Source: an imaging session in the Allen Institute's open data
# A twitch brings a visual cortex neuron at least as much glutamate as its favourite grating, yet the cell answers the grating

About five times a minute, the mouse in this session twitched. Its running wheel rocked for a quarter of a second and came back to rest. Each twitch sent a wave of glutamate onto dendrites in its visual cortex, on average about three times the wave raised by a high-contrast grating filling the screen. The cell body showed no detectable response to it. What did drive the cell was one grating out of fifteen, which delivered no more glutamate to the sampled dendrites.

The session thus shows both sides of one neuron's work: what arrives at its synapses and, for a few minutes, what it makes of it. The input is a busy mixture of vision, body movement and recent history. The output is far more selective than the sum of that mixture would suggest.

## The cell and the experiment

An excitatory neuron in the cortex collects thousands of synapses. Most are excitatory, and each of these can release glutamate when a particular cell, nearby or far away, fires. A fluorescent glutamate sensor on the receiving dendrite turns release into a flash, so watching many spots on one neuron amounts to listening to many of the cells that talk to it.

Here a fast two-photon microscope followed 119 release sites, 200 times a second, for 66 minutes in an awake seven-month-old male mouse. The labelling was aimed at the left visual cortex. Forty-five sites lay in the plane of a cell body, nearly all on the dendrites around it, and 74 lay on branches in a second plane. Some close neighbours share their light, so the sites amount to about 84 distinct sources. A second colour reported slow transients in the cell body, which I take as calcium signals of firing, though single spikes may be missed.

The records name neither the sensors nor the cell type and depth. I infer glutamate from the method and from the brief, local flashes, and I assume that both planes belong to one neuron, probably a pyramidal cell.

The mouse had no task. Drifting gratings appeared for 0.37 s every 0.7 s, with grey between. Three mixed blocks shuffled 15 directions and a blank. Between them came two 18-minute blocks in which one grating repeated on 94% of trials, broken by rare other orientations and by omissions. The session ended with small patches that mapped visual space.

Sizes below are percentage changes in fluorescence, with standard errors. "Pooled" glutamate is the average over all sites. Because it includes resting fluorescence and many unresponsive sites, a few percent is a substantial change.

## A sharp output from scattered inputs

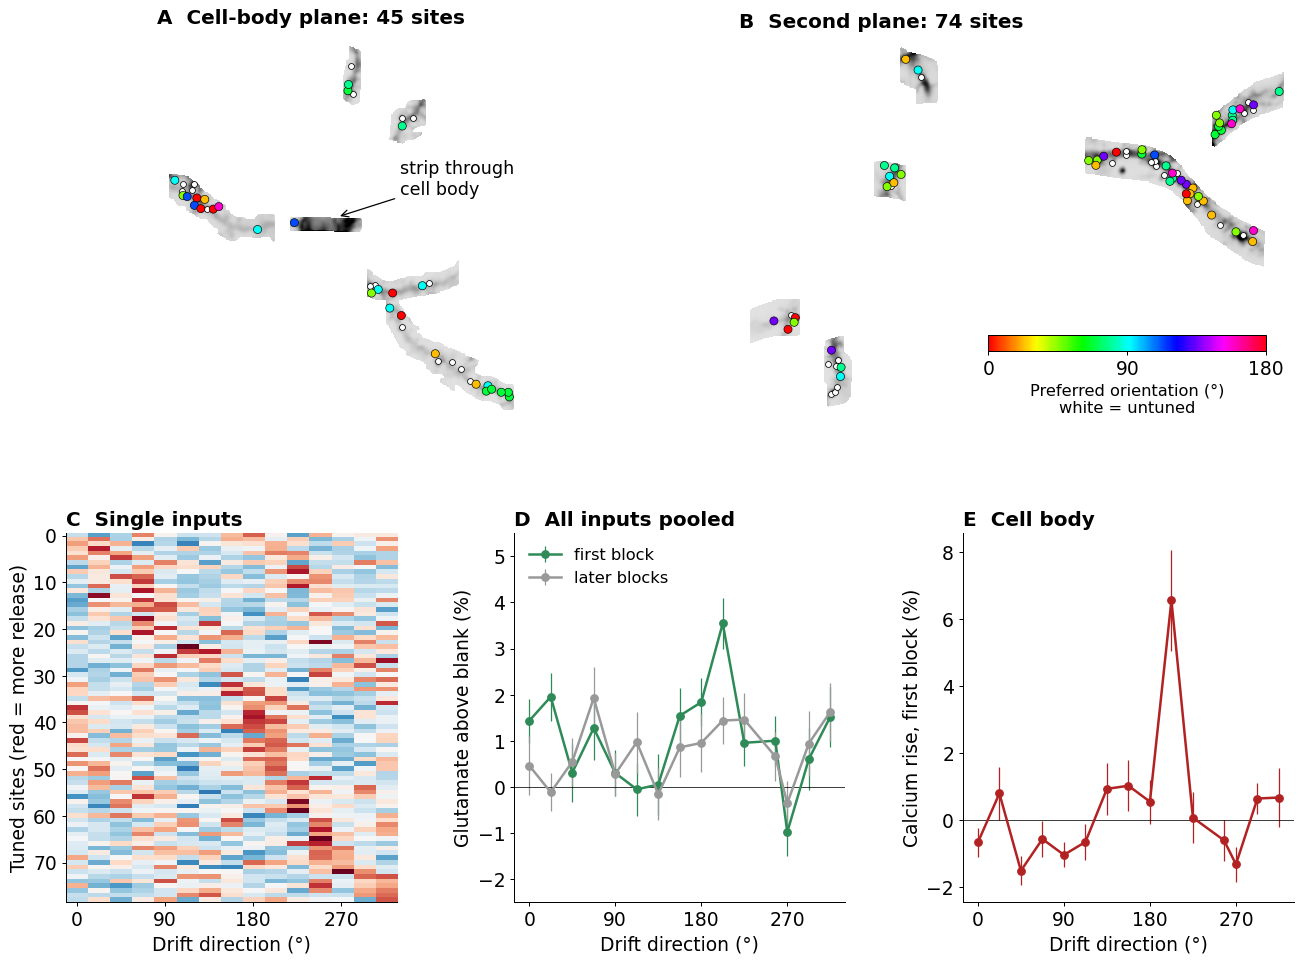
The cell body was very particular (panel E). During the first mixed block, its calcium rose by an average of 6.6% for a grating drifting at 202.5°. It rose by less than 1% for the two neighbouring directions, only 22.5° away, and for the opposite direction. Even the favourite produced a clear transient on just 14 of 45 showings, against 5% of showings for all other gratings.

The synapses showed no such agreement (panels A to C). Two thirds of the sites, 79 of 119, distinguished among directions, and the count was the same when the mouse sat still. Only nine of them shared the cell's favourite direction. Only 27% preferred an orientation within 22.5° of the cell's, where chance gives 25%. Apart from close neighbours, sites on one branch were no more alike than sites on different branches. Such intermingling is known from other glutamate imaging in mouse visual cortex (Nature Methods 2025, PMC12904790).

The inputs were also very unequal. Direction explained 2% of the trial-to-trial variation at the median site, more than 10% at only nine sites, and 52% at the best. That one site, which I will call the strongest input, did favour the cell's orientation.

When pooled, the inputs pointed the right way. In the first block their peak fell at 202.5°, 3.5% above the blank, while other directions ranged from −1% to 2% (panel D). Across the session, the strongest input alone supplied about a third of that direction's advantage. The probable mechanism is a small bias, carried by a few vigorous inputs and sharpened by the threshold for firing.

The agreement did not last. In later blocks the pooled peak no longer stood out, and the cell body showed no detectable tuning. Its indicator had by then faded to a third of its starting brightness, so I cannot tell whether the cell stopped responding or became unreadable. The cell's tuning and its silence after twitches rest on about nine minutes.

## What the body sends to the dendrites

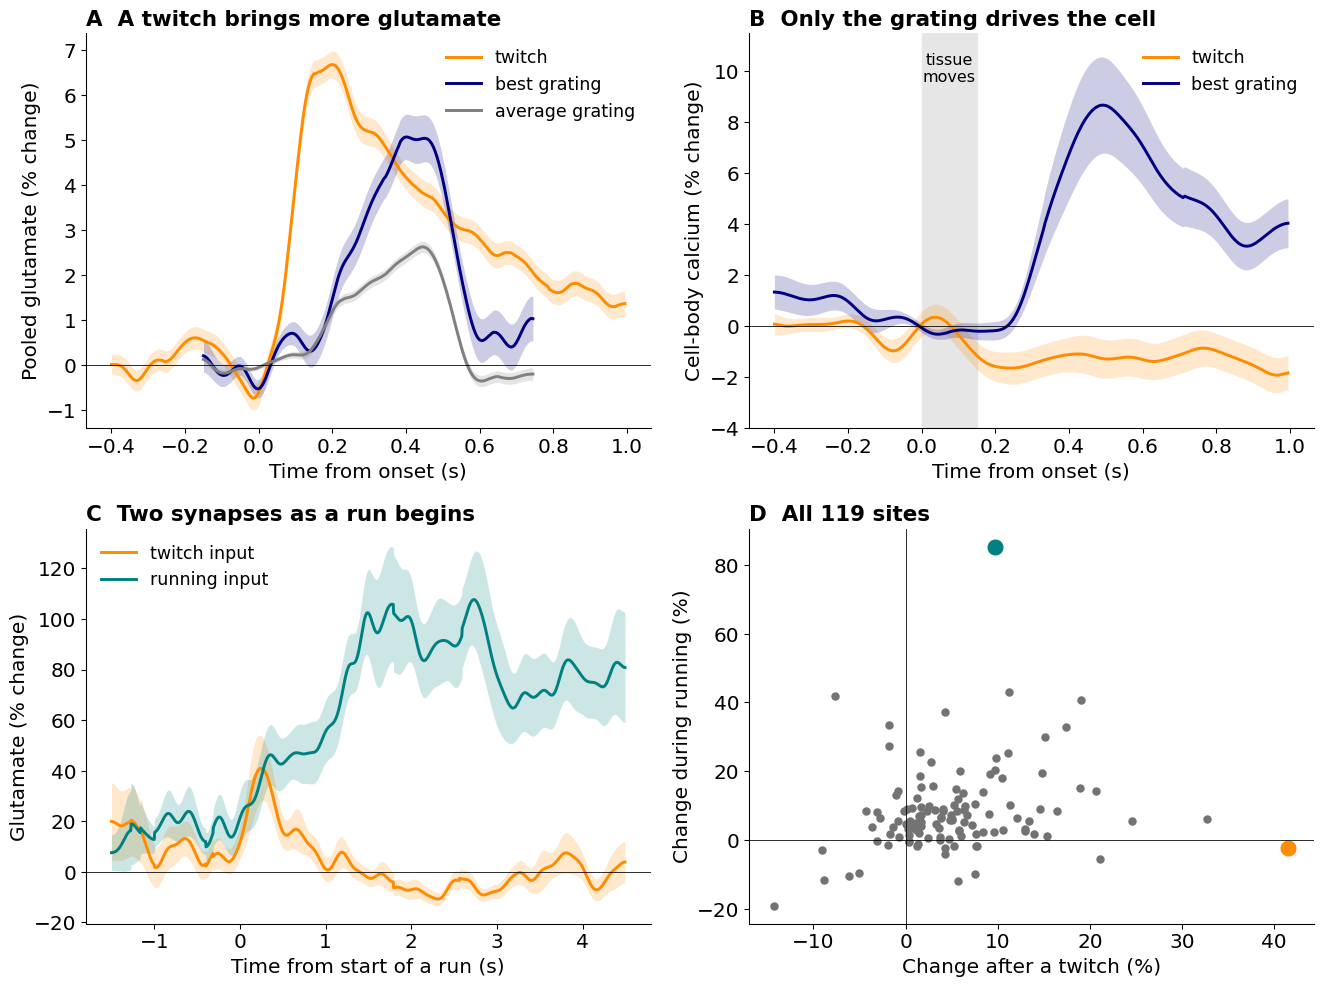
**Twitches bring glutamate without detectable output.** The mouse made 336 isolated twitches, with a median length of 0.28 s. They raised pooled glutamate by an average of 5.2 ± 0.2% over the preceding level. Measured in a similar way, the average grating gave 1.8% and the cell's favourite gave 3.4% (panel A). Release increased at 72 sites and fell at 11. The wave peaked 200 ms after the wheel began to move and stayed above half its height until about 500 ms.

The wave followed the movement and did not announce it. No site increased its release reliably in the half second before a twitch, although three dipped in the last 100 ms. The pooled signal showed at most a 0.4% hint beforehand. These synapses seem to report a movement, or the arousal that comes with it, more than a plan.

Shifting tissue is the obvious rival explanation. It does leave a mark in the cell body's brightness, but that mark peaks within 100 ms and is largely over when glutamate crests. Stripes slipping across the retina are also unlikely to be the main cause, since twitches still raised glutamate by 3.9% when the screen held only a small patch.

The cell body did not pass the wave on (panel B). While its signal was readable, 52 twitches raised pooled glutamate by 6.7%, against 3.9% for the favourite grating. Yet only two were followed by a calcium transient, no more than for a non-preferred grating. Average calcium changed by −1.2 ± 0.7%.

The amount of glutamate in this sample therefore does not determine firing. Location may be part of the reason, because the twitch's surplus landed in the second plane, whose link to this cell is assumed. Around the cell body, twitch and grating were equal, at 3.4% and 3.3%. My guess is that twitches also recruit inhibition, which a glutamate sensor cannot see, or that the grating engages more powerful synapses. Such silence is common: in a large survey of mouse visual cortex, fidgets excited about a quarter of neurons, suppressed a fifth and left the rest unmoved (Ramadan and colleagues, 2022, PMC9512619).

**Running drives many of the same synapses in a different pattern.** The mouse ran for 8% of the session. Running raised pooled glutamate by 8.5% over stillness, with 79 sites up and six down. About two thirds of the sites excited by twitches were among them. But the size of a site's response to twitches said little about its response to running (correlation 0.18, panel D). This was not for lack of precision, as each pattern repeated between the two halves of the session with a correlation near 0.8.

The two extremes make the point (panel C). The best twitch input rose by 41% after a twitch, tripling its rate of detected flashes. It gave one burst as a run began and then returned to its resting level. The best running input rose by only 10% after a twitch, but built up over the first second or two of a run and averaged 85% above rest. One well-chosen site told a second of running from a second of stillness with 84% accuracy, and all sites together reached 91%.

A uniform optical change could inflate the pooled figure, but would hardly produce these two different patterns. The dendrites appear to receive two messages, "a movement has just begun" and "locomotion is under way". Their sources are unknown. They need not be separate from the visual inputs, because 72 of the 79 direction-tuned sites were also affected by movement. The cell body also brightened during several long runs, though moving tissue leaves it uncertain whether this was firing.

## Visual inputs take turns

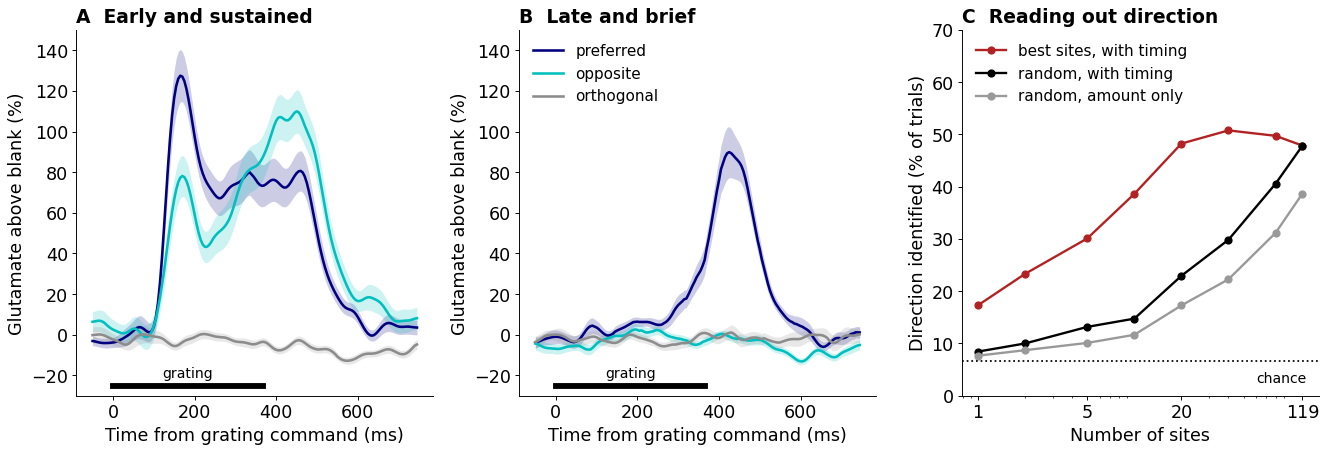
A grating did not switch its synapses on together. Among 24 distinct sites with clear responses, the time to half height ranged from 130 to 435 ms after the grating was commanded, with a median near 290 ms. These times include an unknown screen delay, but the differences between sites do not.

The two most reliable inputs came on by 130 to 155 ms, lasted about as long as the grating, and responded to both directions of their preferred orientation (panel A shows one). Most others were briefer, with a median duration of 200 ms. The example in panel B waited until 365 ms, released for 140 ms, and ignored the opposite direction.

This resembles the classical division between complex cells, which respond to an orientation wherever the stripes lie, and simple cells, which respond when a stripe reaches the right place. Each grating moved only about three quarters of a cycle, so a simple cell would get at most one turn. If so, some apparent direction preference, including the cell body's, may really be a preference for stripe position. The session did not test the two separately.

Timing carried information (panel C). From the amount released at each site, the direction could be identified on 39% of held-out trials, where chance is 7%. Knowing when the release occurred raised this to 48%. The best 20 sites did as well as all 119, whereas 20 random sites reached 23%. Pooled glutamate reached only 8 to 9%. Nearly all the information lies in which synapse is active and when.

Full-screen gratings probably understate what vision can deliver. Twenty-eight sites responded selectively to the position of a small patch, with the clearest receptive fields scattered across 50° of the visual field. One rose by 46% for its best patch and by only 2% for its best full-screen grating. Large stimuli are known to suppress most neurons in mouse primary visual cortex (Current Biology 2013, PMC3661981), although here the patches also had finer stripes.

## Inputs arrive already shaped by the recent past

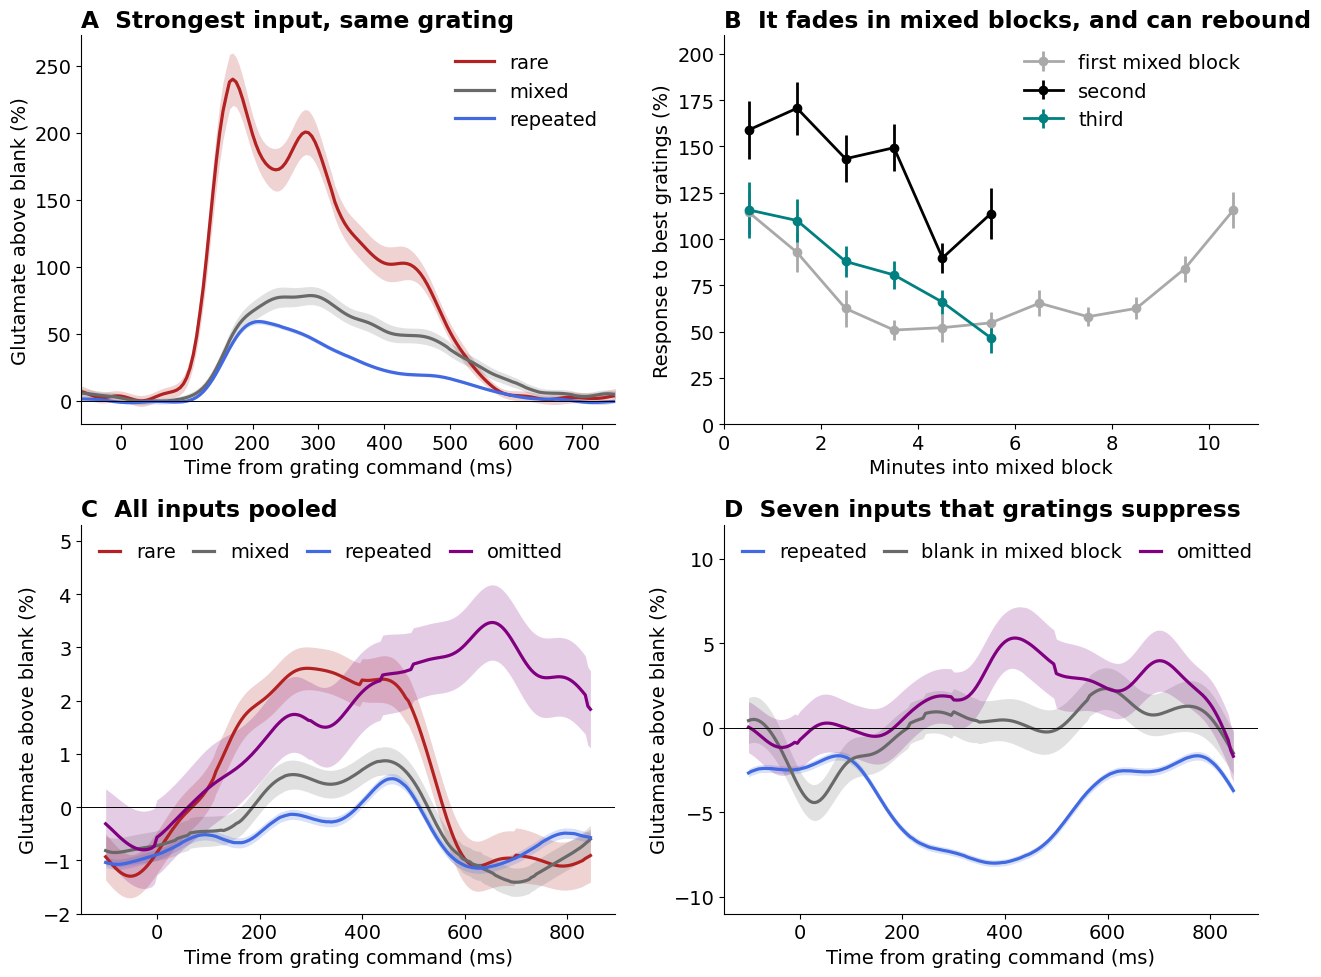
**Rare gratings bring extra glutamate.** In different blocks, the strongest input treated one and the same grating in three ways (panel A). It rose 34% above that block's blanks when the grating was the repeated one, 58% when it was one among many, and 138% when it was a rare interruption. The difference was present from the start of the response and held when the mouse was still. A roughly fourfold effect of context thus exists before the receiving neuron has added anything up.

If this site is a single synapse, simple exhaustion does not explain it. While the repeated grating was driving it every 0.7 s, a rare grating 45° away still produced a 139% response, so it had glutamate to spare. The weakening probably lies upstream, in the pathways that carry the repeated orientation.

Responses to a rare stimulus that exceed those in a mixed sequence are often read as signals of surprise. This input gives a reason for caution, because it also faded during the mixed sequence (panel B). Within about five minutes of the start of each mixed block, it lost about half its response. Some of its apparent surprise may simply be the response of a rested pathway. Yet it recovered fully by the end of the long first block, so slow changes in the animal's state may matter as well as adaptation. Other strong inputs did not fade consistently.

Across all sites, rare gratings delivered 2.0 ± 0.4% more glutamate than the same gratings in the mixed blocks (panel C). The excess was 1.5% without the strongest input and 2 to 3% on trials without movement. Against the opening 90 seconds of the mixed blocks it held on still trials but was uncertain over all trials (0.9 ± 0.8%), so slow fading may explain part of it. Repetition itself barely lowered the pooled signal, by 0.6% or less.

The excess was no uniform alarm. It was clear in three of the four pairings of rare and repeated gratings, and only four sites showed it individually. A 90° grating among 0° repeats added 5.5% around the cell body but 0.8% in the second plane. Rare 45° gratings added about 3% in the second plane and less around the cell body. With only 30 trials per pairing these contrasts are tentative, but they suggest that context boosts the particular inputs that carry each stimulus.

**A missing grating brings more glutamate than a repeated one.** When the repeated grating was left out, pooled glutamate climbed slowly. From 300 to 800 ms it averaged 2.3 ± 0.5% above the preceding repeats, or 2.0% with the mouse still (panel C). A blank in a mixed block exceeded the preceding gratings by only 0.5 ± 0.3%.

Part of this is release from suppression. Gratings in general excited 20 sites but reliably reduced release at seven, by 5 to 14%. When a grating was omitted, those seven escaped their usual dip and stood about 9% higher than during repeats (panel D). They supplied a fifth to a quarter of the pooled rise. More broadly, sites that rose during omissions also tended to rise during ordinary blanks (correlation 0.58).

The slow climb and this overlap suggest a network rebounding from regular stimulation. An expectation signal remains possible, since omissions outdid ordinary blanks. But blanks were also three times more common, and the rhythm was equally predictable in both kinds of block.

## Between the stimuli

Release did not stop when the screen was grey. Sites gave about 1.2 detectable flashes a second, each some 30 ms wide, during blanks and gratings alike, although the count depends on the threshold and includes noise. The average grating mostly changed which inputs were active. It lifted the pooled level only 0.9% above that of a blank.

In the grey gaps, with the mouse still, well-separated sites were almost independent, with a mean correlation of 0.013. Nearly touching sites reached 0.32, but shared light or spreading glutamate could produce that, so it is not evidence of clustered wiring.

The faint coupling between distant sites nevertheless had some structure. Pairs that fluctuated together on grey also fluctuated together during gratings (correlation between the two patterns, 0.37, or 0.21 across different halves of the session). That structure had almost nothing to do with shared direction preference (0.02). It had slightly more to do with shared responses to twitches (0.12), even though the wheel was not moving. Small changes in arousal may link these inputs, as may tissue shifts from movements too slight to turn the wheel. The grey periods lasted a second at most, so true rest may look different.

## What this neuron suggests

This is one presumed neuron in one mouse, seen through a small fraction of its synapses. Glutamate reports what is released, not the current it produces, and neither eye nor face was filmed.

Within those limits, the dendrites received a steady background of nearly independent inputs. Movement raised many of them at once. Vision rearranged them in identity and time, with a few reliable synapses carrying much of the message, and recent history had already scaled that message before it arrived. The cell responded to a modest, specific pattern and let a broader one, at least as large, pass. The difference presumably lies in what could not be seen here: the strength of each synapse, the unsampled branches, and the inhibition that arrives alongside.

